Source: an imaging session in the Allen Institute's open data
# Inhibitory neurons in visual cortex keep reporting a picture that the mouse does not act on

For an hour a mouse sat in front of stationary stripes that turned by a right angle, typically every nine seconds. A prompt lick after each turn would have earned water. The mouse managed this on 8 of 301 chances, and on none of the last 203. Yet the inhibitory neurons of its primary visual cortex registered the turns and kept reporting the picture in between. Fifteen seconds after anything had moved on the screen, their activity still identified which of four gratings was there. They even separated gratings of the same orientation, which should differ only in where the light and dark stripes fall.

This steady picture lay beneath much larger swings that followed the animal's state. A grating change quieted one large group of cells for several seconds, and a drop of water was followed by half a minute of raised activity in the same group. A smaller group near the brain's surface fell unusually quiet after vigorous movement.

## The cells and the situation

Cortical inhibition comes from several families of neurons. Parvalbumin (PV) cells mainly inhibit the cell bodies of excitatory neurons, and somatostatin cells inhibit their dendrites. VIP cells mainly inhibit other inhibitory cells. Neurogliaform cells, common near the surface, supply slow and diffuse inhibition.

In this 16-week-old male mouse, all of these families were targeted together with the calcium indicator jGCaMP8s. A two-photon microscope followed 578 cell bodies about eleven times a second, in eight planes 36 to 320 µm below the surface of one patch 400 µm across. That spans roughly layers 1 to 3. The cells' families are unknown, so every assignment below is a guess. Activity is given as ΔF/F, the change in fluorescence as a percentage of the cell's baseline. Shading in the figures is the standard error across events.

The session belongs to the first stage of training in a change-detection task, which uses static, full-field gratings (Garrett et al., 2020, eLife). One grating replaced another 333 times, with no blank between them. The four gratings were set at 0°, 90°, 180° and 270°. A half turn leaves orientation unchanged, so 0° and 180° are twins, as are 90° and 270°. I take twins to differ in stripe position, although the size of the offset is not recorded.

The mouse licked in time for 2.7% of real changes and 3.6% of sham changes, at which the picture stayed the same. It therefore showed no sign of using the rule. After ten misses in a row the next change brought a free drop, about every two minutes, and the mouse did drink these. It ran on its wheel for only about 100 seconds in all.

## Most cells report an unchanging picture for as long as it lasts

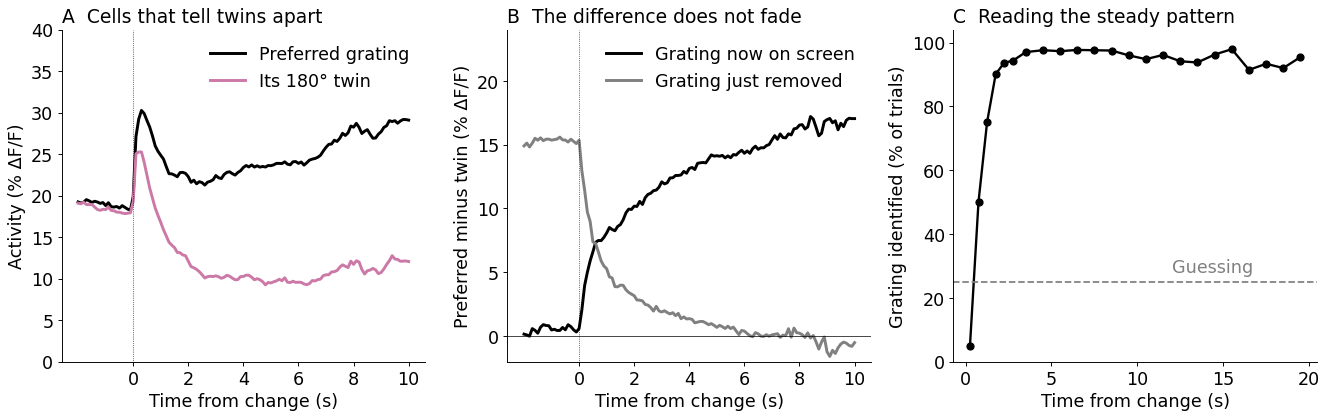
Between 2.5 and 6.5 seconds after a change, with the mouse sitting still, 368 cells (64%) distinguished the twins of at least one pair. That count allows for fluctuations shared by the whole population; without the allowance it is 297. With the twins' labels shuffled, almost none passed. The typical difference was 10% ΔF/F, and preferences in the first half hour predicted those in the second (correlations of 0.83 and 0.67 for the two pairs).

Twins evoked population patterns as far apart as those evoked by gratings at right angles. Each pair was separated by about 40% of cells, and 31% preferred one orientation once the twins were pooled. Selective cells responded briefly to either twin, then settled above their earlier level for one and below it for the other (panel A, from trials not used to choose the cells).

The pattern across cells identified the grating on 97% of held-out trials at six seconds, and on 47 of the 48 occasions when a grating stayed up for sixteen (panel C). Misaligned stimulus sequences gave at most 52%. Average activity alone gave 25%, which is chance. The information lay in which cells were active, and a pattern learned in the first half hour was still 97% accurate in the second.

The difference between twins even seemed to grow, from 8% ΔF/F at one second to 14% at six (panel B). Much of this is probably calcium accumulating, because the estimated firing difference was largest in the first half second and then held at 60 to 70% of that size. When a grating was removed, its signature halved in about half a second and had nearly vanished by six. That lingering calcium probably explains the poor first second in panel C. The cells showed no sign of a longer memory for the picture.

Inhibitory cells such as PV cells are known to be broadly tuned to moving gratings, although neighbours differ in what they prefer (Znamenskiy et al., 2024, Neuron). Broad orientation tuning evidently leaves room for considerable information about a stationary scene. The likely source is continuing input from cells that signal light or dark at particular places in the visual field. Small eye movements could keep refreshing that input.

## Stripe preference is roughly mapped for one pair and is commoner at depth

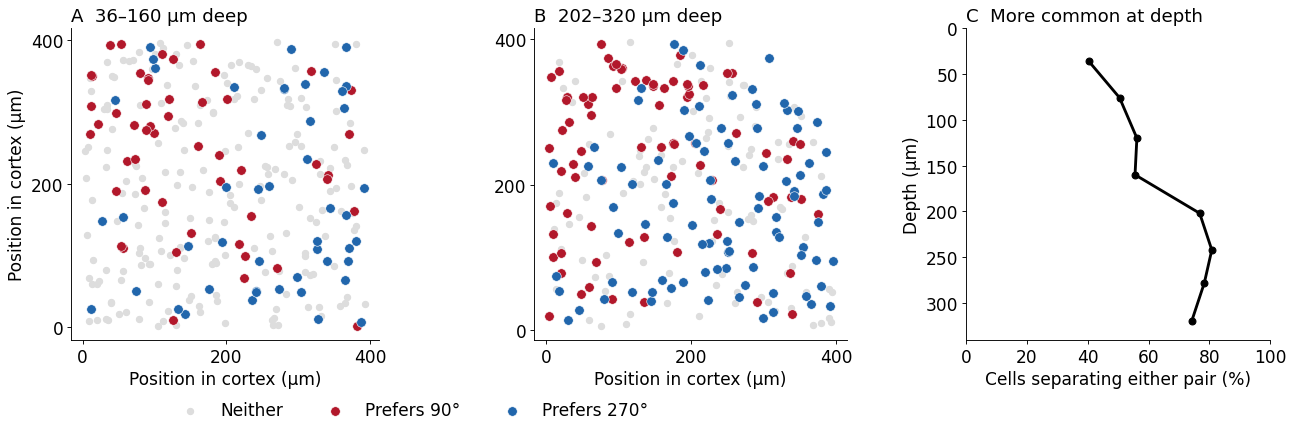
If the cells respond to where the stripes fall, their preferences should shift across the cortex, which holds a map of visual space. For the 90° and 270° twins they did. In the third of the field at one side, 78% of selective cells preferred 90°. In the opposite third, 27% did. The gradient ran in the same direction in the upper and lower four planes (panels A and B). Its correlation with position was 0.39, against at most 0.15 when positions were shuffled.

The map was loose. Selective cells within 50 µm of each other sideways agreed only 60% of the time. The neuropil, the mesh of inhibitory fibres between the cell bodies, carried a much smoother version (correlation 0.79). Stray light from this mesh does not explain the cells' preferences: differences in cell bodies were four to five times larger, and the gradient survived subtracting the neuropil in full.

The other pair of twins gave gradients that ran in different directions in the upper and lower planes, which counts against the simplest version of this account. Receptive fields were not mapped, so the link to visual space is untested.

Twin selectivity rose from 40% of cells at 36 µm to 78% in the four deepest planes (panel C). Fifty cells from the top plane identified the grating on 69% of trials, while fifty from 242 or 278 µm reached 94%. The deeper cells lie nearer the main input from the thalamus, and may inherit its sensitivity to local light and dark more directly.

## A change excites fast cells and quiets slow ones

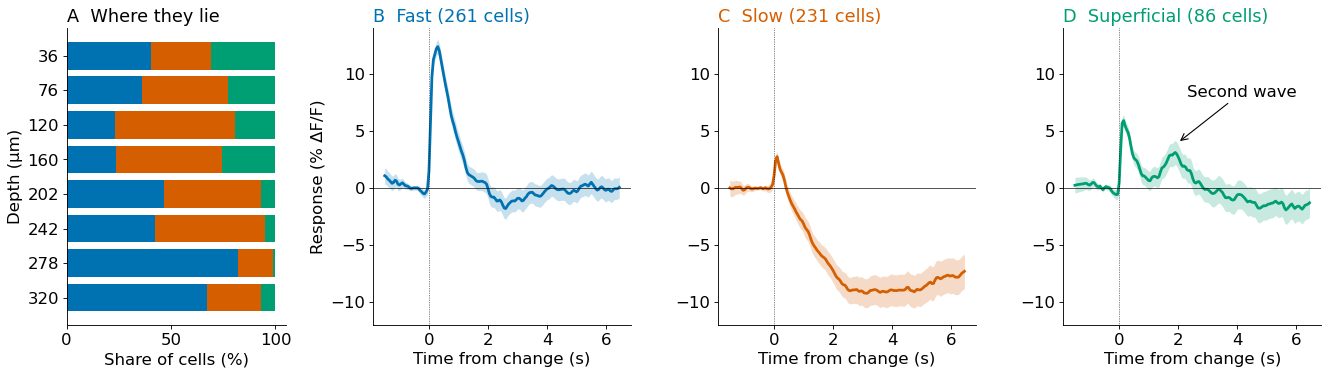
Apart from their average visual responses and the fluctuation common to all, the cells tended to vary together in three groups. These are regions of a continuum, so their sizes depend on where the borders are drawn, but 87% of cells fell in the same group in both halves of the session.

The 261 fast cells had fluctuations lasting about 1.7 seconds, and made up 76% of the two deepest planes. The 231 slow cells had fluctuations lasting about 8 seconds, and were commonest at 120 to 242 µm. The remaining 86 cells were superficial, with 73 of them at 160 µm or above. Slow cells were brighter than fast cells, and abundant indicator can slow a signal, but the difference in timescale remained among cells of similar brightness.

Over 293 unrewarded changes, 65% of all cells were excited in the first half second, or 51% with the neuropil subtracted in full. This response was strong at the very top and the bottom of the imaged column (9% and 11% ΔF/F) and weak in between (4%). Among fast cells, 89% were excited. Their signal rose within about one imaging frame, peaked at 12% ΔF/F at 0.3 seconds and had halved by 0.8 seconds. It did not weaken reliably over the hour.

Slow cells gave only a blip and then sank. Two to four seconds after the change, 72% of them were below their earlier level. The group fell by 9% ΔF/F from a starting level of 34%, and was still down by 7% at six seconds. The fall was as large when the mouse sat still, persisted in trials long after any water, and was absent at sham changes. It ranged from 16% for the 270° grating to almost nothing for the 180° one. The group happened to start low before the latter, which explains only part of the difference.

VIP cells are known to be suppressed by high-contrast gratings (Millman et al., 2020, eLife) and by the onset of familiar images (Garrett et al., 2020). My guess is that the slow group is rich in VIP cells and the fast group in PV and somatostatin cells. A new grating would drive the fast cells, which would inhibit the slow ones. The suppression long outlasts the fast burst, however, so it needs something further, such as slow synaptic inhibition or a withdrawal of excitation, in addition to the decay of calcium.

## In a still mouse, superficial cells answer a change twice

The superficial group responded at once, fell back by one second, and then rose again to a second peak at 1.9 seconds (panel D above, all unrewarded changes). Nothing happened on the screen at that moment. In trials without licking or appreciable wheel movement, the climb from dip to second peak was 3.4% ΔF/F. It appeared after all four gratings and in both halves of the session. It did not follow sham changes, and was undetectable in the third of trials with movement or licking.

Forty-four cells had a distinct peak at that time, and 33 of them belonged to this small group. The wave is a modest average effect. The group climbed on 59% of still trials, against 44% at random still moments.

Its delay is far too long for direct visual input. It might be a rebound as inhibition from the first burst wears off. It might also be a late signal from other brain areas, whose fibres are concentrated near the surface. A delayed eye or pupil movement cannot be excluded.

## The population surges together about thirteen times a minute at rest

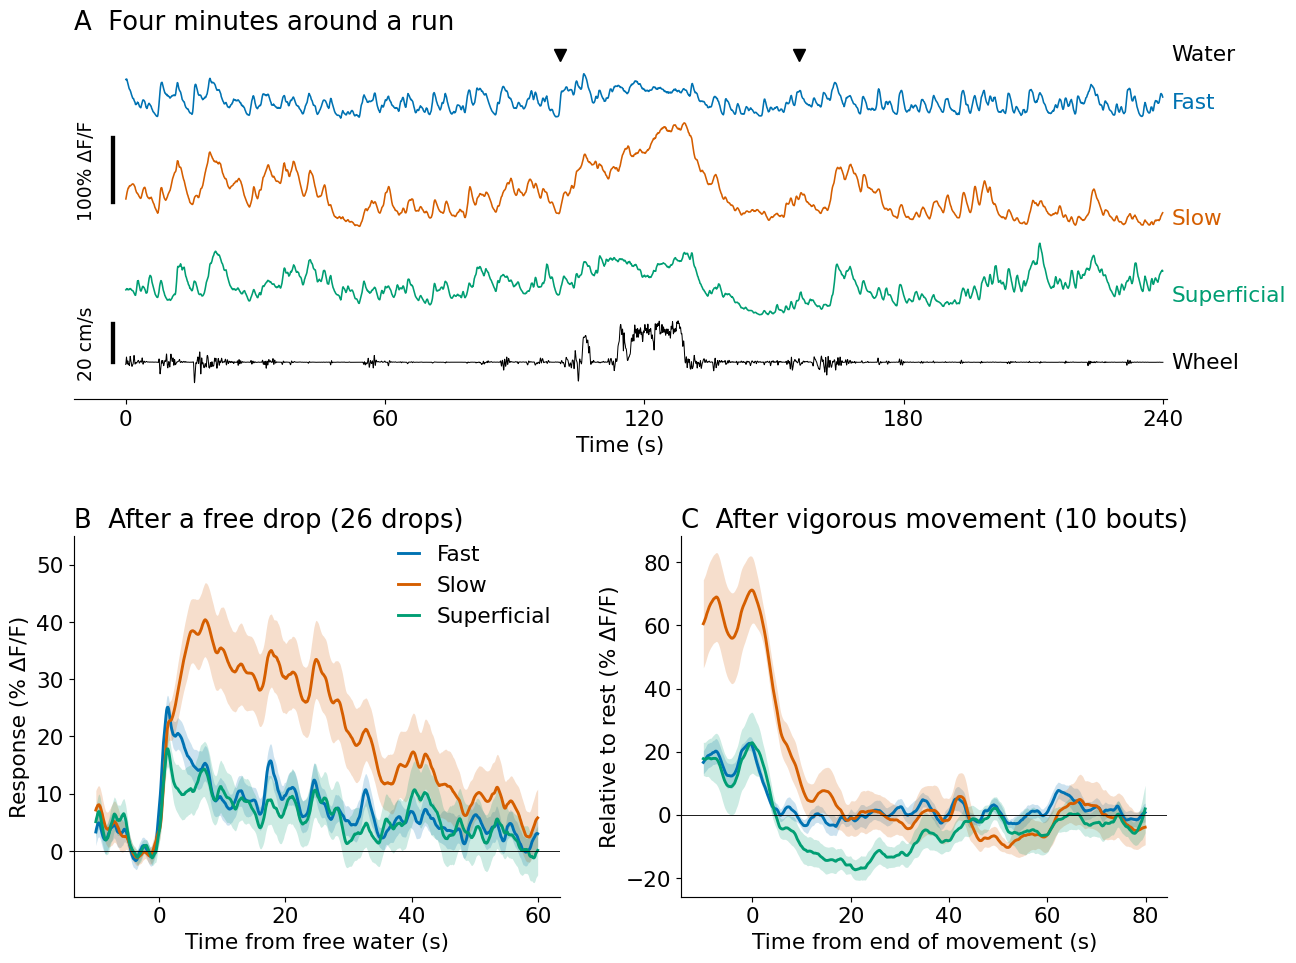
Reliable as it was, the average response to the gratings accounted for only 7% of the variance of a typical cell. A single fluctuation shared across the population accounted for 35% (26% with the neuropil subtracted in full), and 98% of cells followed it in the same direction. Pairs of cells had a mean correlation of 0.30. This barely fell with distance, from 0.32 for near neighbours to 0.28 beyond 300 µm, and it was still 0.25 when the wheel was at rest. Activity was dense and continuous. Only 11 cells had the strongly skewed traces that mark rare, large events.

Movement raised activity in 520 cells and lowered it in three. During running, slow cells rose by about 80% ΔF/F, against 24% for fast cells and 22% for superficial cells (panel A shows one run). Such uniformity is unlikely to come from the brain shifting under the microscope, which should brighten some cells and dim others. It agrees with the finding that running excites VIP, somatostatin and PV cells alike when a visual stimulus is present (Pakan et al., 2016, eLife).

Even with the mouse at rest and the picture unchanged, fast cells surged at least as steeply as they did at a typical grating change about 13 times a minute. There were 271 such surges in 21 minutes, and none when the cells' traces were shifted in time against one another. Real changes came less than half as often. About 35% of surges came with a tiny twitch of the wheel, compared with 10% of random resting moments, so many probably reflect brief arousal or small body and eye movements.

A rise in the fast cells is thus ambiguous evidence that the picture changed. The slow cells helped only partly: they rose by 11% ΔF/F in the first 0.8 seconds of a surge, and by 5% after changes that drove the fast cells comparably. The full pattern across cells told the two kinds of event apart 95% of the time within half a second.

## After a drop of water, the slow cells stay up for half a minute

When a change came with free water, the slow cells reversed their usual response (panel B). The mouse began licking about 1.2 seconds after the change. Fast cells peaked at about that time and then subsided, whereas slow cells kept climbing for about seven seconds. Between 10 and 30 seconds after the drop they averaged 31% ΔF/F above their earlier level, and they were up after 23 of the 26 drops examined. Free drops came after long lapses, when these cells were at half their average level, but unrewarded changes from an equally low start were followed by a rise of only 4%. Nearly all slow cells (97%) took part, and the effect ebbed over about a minute, spanning several further gratings.

The rise was closely tied to how much the mouse moved afterwards (correlation 0.70). It averaged 47% ΔF/F after the more restless half of the drops and 13% after the calmer half. Yet it bridged the pauses: in moments free of licking and wheel movement, the slow cells were still up by 23%. Slow calcium clearance is unlikely to explain it all, since the same cells lost most of their running signal within ten seconds of stopping.

Reward is known to recruit VIP cells across the cortex, in a way that arousal only partly predicts (Szadai et al., 2022, eLife). Here arousal is the simpler reading. Cells that responded most to water also responded most to running (correlation 0.65). The eight earned rewards, which mostly came during spells of frequent licking, produced a smaller and uncertain rise of 11 ± 10% ΔF/F at 10 to 20 seconds. Most free drops probably roused a disengaged animal, perhaps with a neuromodulator such as acetylcholine or noradrenaline holding the slow cells up.

## After exertion, the superficial cells go quiet

Ten bouts of running or vigorous wheel movement, lasting 7 to 35 seconds, ended early enough for their aftermath to be followed. Fast and slow cells returned to their ordinary resting levels. The superficial cells fell well below theirs (panel C). Between 10 and 30 seconds after the movement ended, they averaged 7% ΔF/F, compared with 20% during rest in general. The undershoot involved 92% of the group's cells and faded over about 40 seconds. It followed nine of the ten bouts; the exception was the first run, during an opening series of free drops. With weaker bouts included, it followed about two thirds.

A shift of focus is an unlikely cause. The raw fluorescence of these cells fell by 9%, against about 2% for the neuropil around them and for other cells in the same planes. The undershoot also remained when the group was defined without using those periods.

For these cells, sitting still after a run is a different condition from sitting still at other times. They may carry a slow adaptation current that builds during activity, or they may depend on an input that is withdrawn after exertion. Their position suggests neurogliaform cells or cholecystokinin-expressing cells, whose families tend to be more active during running (Bugeon et al., 2022, Nature). If they inhibit the dendrites that reach layer 1, those dendrites would be partly released for some tens of seconds after a bout. That consequence is a conjecture.

## What one session can show

These results come from one patch of cortex in one mouse, and they say nothing about how the responses change with learning. No eye or pupil measurements were available, so arousal is inferred, and a still wheel does not guarantee a still face. The focus drifted by 8 to 14 µm over the hour, most in the upper planes, although stripe preferences, their depth trend and group membership held across it. About 3% of the cells are probably counted twice, through a dendrite or part of the cell body in a neighbouring plane.

Within those limits, the mouse's failure at the task cannot be put down to missing visual information in this part of cortex. The inhibitory network signalled the changes and identified the gratings throughout the hour. Which cells were active described the picture, while about half of the variation in their overall level followed the animal's movement and drinking in the preceding seconds.

